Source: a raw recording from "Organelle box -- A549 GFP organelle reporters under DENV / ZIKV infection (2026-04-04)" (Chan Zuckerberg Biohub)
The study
Live A549 human lung adenocarcinoma cells, each well carrying one GFP-tagged organelle marker, were imaged in 3D every 6 hours on a spinning-disk confocal under three conditions, uninfected, Dengue virus or Zika virus. For this marker there is one well per condition, with 9 fields each.

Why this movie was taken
It is one field of the Zika virus well (C6), one of many recorded to follow organelle reporters during infection; it was not chosen for what it shows and may be uneventful. Left: GFP-tagged RPL36, a marker for ribosomes, as a maximum projection that may not span the cells' whole depth, shown with gamma 0.7; the brightest parts can saturate. Right: label-free phase, one plane. Scale 0.352 µm per pixel. There are only 5 frames, at 0, 6, 12, 18 and 24 h after the first; filming began a few hours after virus was added, and the dose is not given. No channel reports which cells are infected. Cells can move, divide or detach unseen between frames. Display contrast is fixed; bleaching, drift and focus are not corrected. Fields of one well may overlap and are not independent replicates.

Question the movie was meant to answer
In a well given Zika virus, do the distribution or brightness of the RPL36 reporter, or the cells' shape and number, change over 24 h, and if so how, compared with the uninfected and Dengue wells?

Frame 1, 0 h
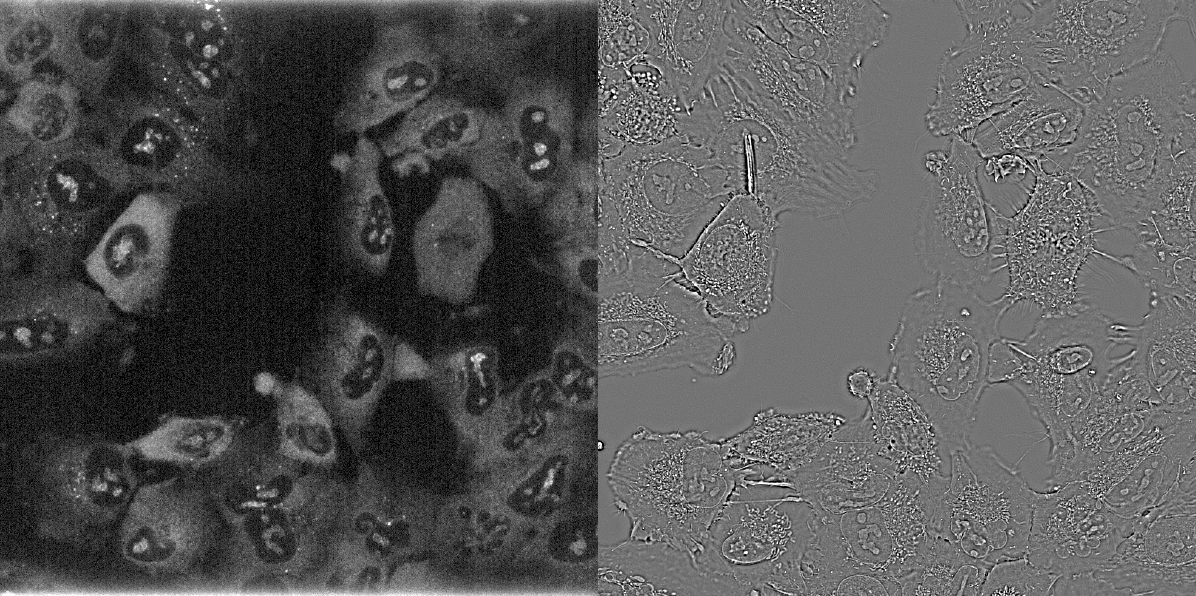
These A549 cells are making ribosomes, and GFP-RPL36 marks several stages of that work. RPL36 belongs to the large (60S) subunit. It is made in the cytoplasm, imported into the nucleus, built into pre-60S particles in the nucleolus, then exported to translate mRNA. Most cells show the matching pattern: bright, often multiple nucleoli, a dark nucleoplasm that particles presumably cross without accumulating, and a diffuse cytoplasmic pool. Free tagged protein could add to any of these signals.

Zika's positive-strand RNA genome must be translated by host ribosomes at the ER, and in other work flavivirus capsid protein reaches nucleoli [PMC5709411] and infection represses host translation [PMC5225315]. The experiment therefore asks whether nucleolar assembly, the cytoplasmic pool or cell survival changes.

At this early time most cells are spread and attached, in a sheet broken by a cell-free gap. One compact cell, held by retraction fibres, is in mitosis, near metaphase: it has no nuclear outline or nucleoli, RPL36 fills the whole cell, and a bar about 11 µm long across its middle, with roughly half the surrounding signal, matches aligned chromosomes. Ribosome assembly stops while its nucleoli are dissolved. Several other nuclei are already lobed, folded or indented around granular cytoplasm, some with RPL36 puncta in the notch, so irregular nuclei belong to the baseline. Cytoplasmic signal varies severalfold, probably from differing expression and cell thickness. Other cells carry perinuclear puncta, possibly lysosomes or aggregates, and one bears a rounded GFP-positive protrusion, perhaps a bleb. None of this identifies infected cells.

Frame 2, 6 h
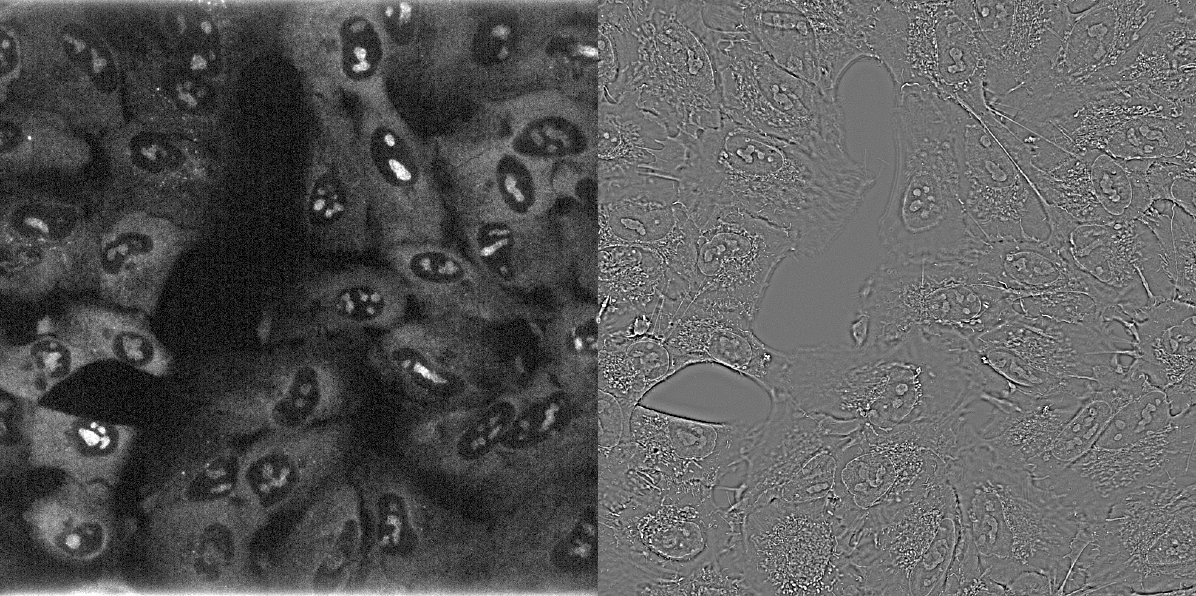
The cells are spreading and migrating into the open space, so the sheet is becoming more continuous. The broad gap has narrowed to a channel and a small hole, with bare area down from about 15% to 5% of the field, and more nuclei now lie in view, though cell movement, division or field drift could all contribute. The smooth, concave edge of the hole suggests cells pulling against their attachments, probably through contractile actin.

Ribosome production shows no general collapse: nearly all nuclei keep GFP-RPL36-rich nucleoli, a dark nucleoplasm and a diffuse cytoplasmic pool. A few nucleoli are much brighter than most, perhaps from higher reporter expression, more pre-60S assembly or slower export; steady brightness cannot separate these. Perinuclear puncta are less conspicuous.

The mitotic cell is gone from its place, and the cells there are spread and in interphase. It has probably finished dividing and rebuilt its nucleoli, since mitosis normally takes much less than six hours, but its daughters cannot be picked out. Widespread rounding or loss is absent, so infection is either early, limited or not yet altering this reporter. Spreading needs no viral explanation: cells in uninfected fields also close their gaps.

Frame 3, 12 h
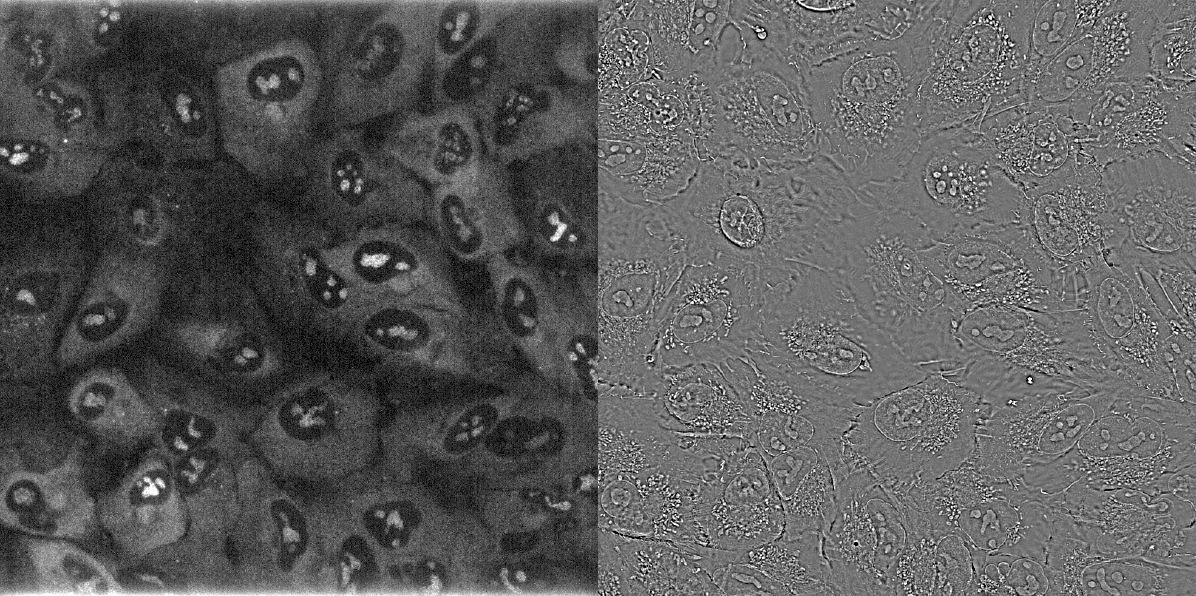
The cells have closed the open space: the channel and the arched hole seen at 6 h are now covered by thin, dim cytoplasm, making the sheet nearly continuous. Spreading and migration probably did this. Recognisable neighbours appear to have shifted in different directions, which field drift alone would not explain. Such closure shows that attachment and motility persist across much of the sheet.

Ribosome assembly also looks maintained. GFP-RPL36 still fills most nucleoli, and probably the same cells kept their very bright, lobed nucleoli or their several round ones, so these look like lasting cell-to-cell differences rather than a response to virus.

A few cells now have a diffuse RPL36-rich patch beside the nucleus. Zika reorganises perinuclear ER in other work, so ribosomes could be gathering there, but locally thicker cytoplasm or accumulated tagged protein fits too. One compact cell has a small, sharply outlined nucleus and dim nucleoli, perhaps from stress or its height in the sheet. Neither sign identifies infection.

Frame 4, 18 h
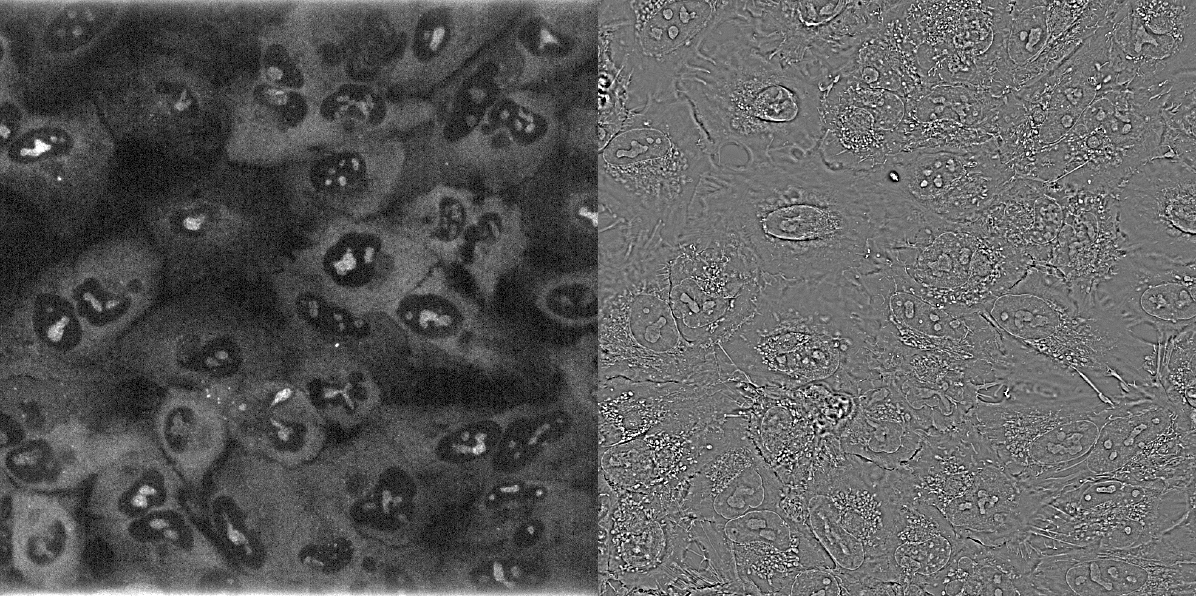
Many cells now have strongly reshaped nuclei, some kidney-shaped or crescent-shaped around rounded, RPL36-containing cytoplasm, with a few small dark bodies beside them that could be vacuoles, micronuclei or nuclear lobes. In other work, Zika draws ER into perinuclear replication compartments [PMC10754076], and such a mass could indent the nucleus. This is not a new kind of shape, however: several nuclei here were lobed or notched at 0 h, and lobed nuclei also occur in uninfected A549 fields at similar times. A rise in number or depth of indentations is therefore only an impression, and crowding in the closed sheet could contribute. The RPL36 patches at 12 h may have been an earlier stage of these masses, but the cells are too rearranged to link them.

Ribosome assembly persists: most nuclei keep bright nucleoli, although two strongly indented ones have dim, poorly defined nucleolar signal. Beside one indented nucleus lies a very bright elongated body. Phase shows it as a smooth, nucleolus-like mass in a thin outlined compartment, so it is probably a nucleolus in a second lobe or neighbouring nucleus, with granular cytoplasm held between, rather than a dying fragment.

The clearer sign of injury is a rough, refractile clump with RPL36 puncta nearby, possibly a dying cell or its remains; another lies at the field's edge. Most neighbours stay spread, so any damage is local.

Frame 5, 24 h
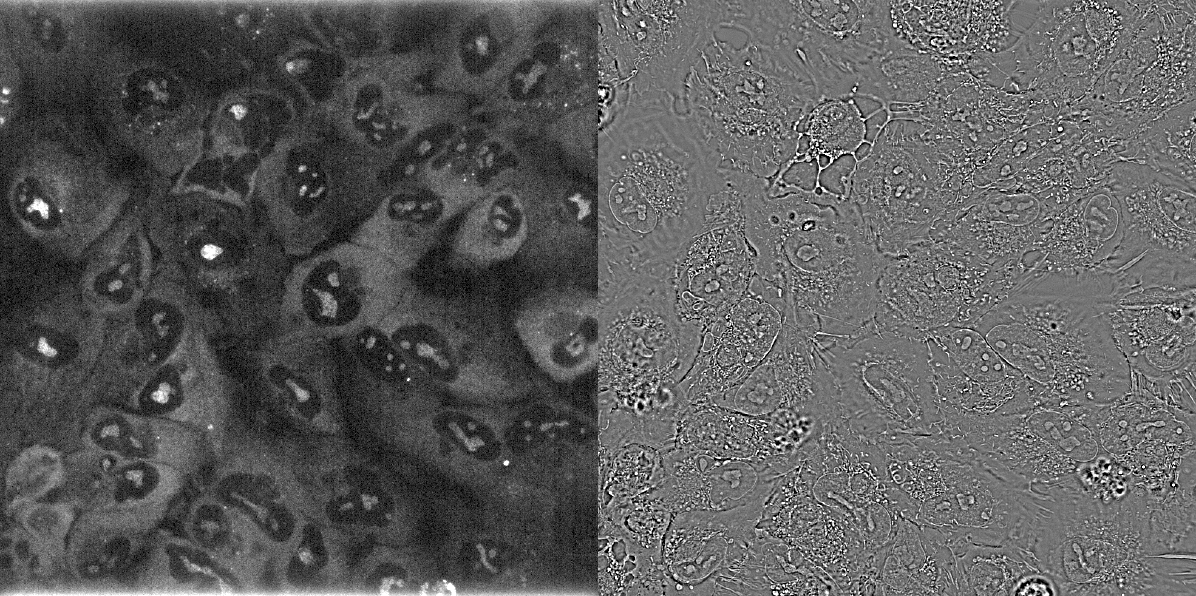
Injury is now more evident, while ribosome assembly continues in the surviving cells. Refractile, blebbed or rounded clumps have increased to about five, most likely dying cells or their debris. Three carry little RPL36 signal, whereas those at the field's edges contain bright RPL36. None of three uninfected fields has such clumps at this hour, but another Zika field and a Dengue field do, which makes virus-related death more likely, though there is only one well per condition.

One cell has a granular body ringed by polygonal spaces separated by thin strands. The spaces hold less RPL36 than nearby cytoplasm, but two to three times the signal of bare gaps in other frames, so cytoplasm or a neighbour probably lies above or below them. That fits large vacuoles somewhat better than bare substrate exposed by contraction, though both remain possible. In other work Zika can swell ER into large vacuoles and kill cells that way [PMC6971992], but neither the ER nor infection is marked here.

Nuclear deformation persists. The large cell with bright nucleoli still has a rounded indentation, and a nearby nucleus, probably one already indented at 18 h, is lobed around RPL36-containing cytoplasm with puncta. A perinuclear mass could be pressing on such nuclei, but lobed nuclei are also present in uninfected fields.

Most nuclei keep distinct nucleoli and a cytoplasmic pool, so cell damage has not meant general nucleolar collapse.

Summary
Ribosome production links nucleolus and cytoplasm: RPL36 enters the nucleus, joins pre-60S particles in nucleoli, and leaves in large subunits that translate mRNA, potentially including Zika RNA. GFP-RPL36 shows where the protein is, not synthesis or translation rate. At 0 h most cells had bright nucleoli, a dark nucleoplasm and a diffuse cytoplasmic pool, in a sheet broken by a wide gap; one cell was near metaphase, and several nuclei were already lobed or notched. By 6 h the gap had narrowed and by 12 h it was covered, most likely by spreading and migration, although the view may also have shifted. Some cells then had perinuclear RPL36 patches. At 18 h many nuclei were indented or crescent-shaped around RPL36-containing cytoplasm, and refractile clumps suggested death. By 24 h about five clumps were present and one cell was surrounded by polygonal, RPL36-poor spaces. Most cells stayed spread and kept the original nucleolar pattern, so injury was local and the compartments of ribosome assembly persisted.

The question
Partly. RPL36 distribution is largely stable: nucleolar and cytoplasmic pools persist in most cells in all five frames. Mean signal over the field rises by about a quarter to 18 h, mostly because cells cover the bare area; uninfected fields rise too, and nucleolar brightness stays nearly flat. Uncorrected bleaching and focus could hide a modest change. Gap closure also occurs in uninfected fields and needs no virus. Nuclear indentation is not specific: it is present at 0 h here and in uninfected fields, and whether it becomes commoner or deeper was not measured. More nuclei are in view after 0 h, but movement prevents a growth estimate. The best candidate for an infection effect is late death: at 24 h blebbed clumps are present here, in another Zika field and in a Dengue field, but in none of three uninfected fields. With one well per condition and infected cells unmarked, this is suggestive, not proof.

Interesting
1. Nuclei bend around RPL36-containing cytoplasm, most strikingly at 18 and 24 h. A perinuclear viral replication compartment could press on them, but milder lobing at 0 h and in uninfected wells shows that natural A549 irregularity or crowding can do it too. Stain viral dsRNA or NS3, ER and lamin, and score indentation blind against uninfected fields.

2. At 24 h one cell has polygonal spaces poor in RPL36, yet its apparent nucleus retains a bright nucleolus. The spaces are brighter than bare gaps, so large, perhaps ER-derived, vacuoles are somewhat likelier than contraction over bare substrate. With one cell, confidence is low. Image ER and membrane markers every few minutes, with a viral antigen and a death dye.

3. Some small nuclei at 18 and 24 h hold a single, compact, very bright nucleolus, while neighbours have several or lobed ones. This could mean nucleolar stress, fusion of nucleoli or high reporter expression, but similar nuclei occur in an uninfected field and no trend is established. Measure nucleolar number per tracked cell, with nascent rRNA labelling and fibrillarin, against infection status.

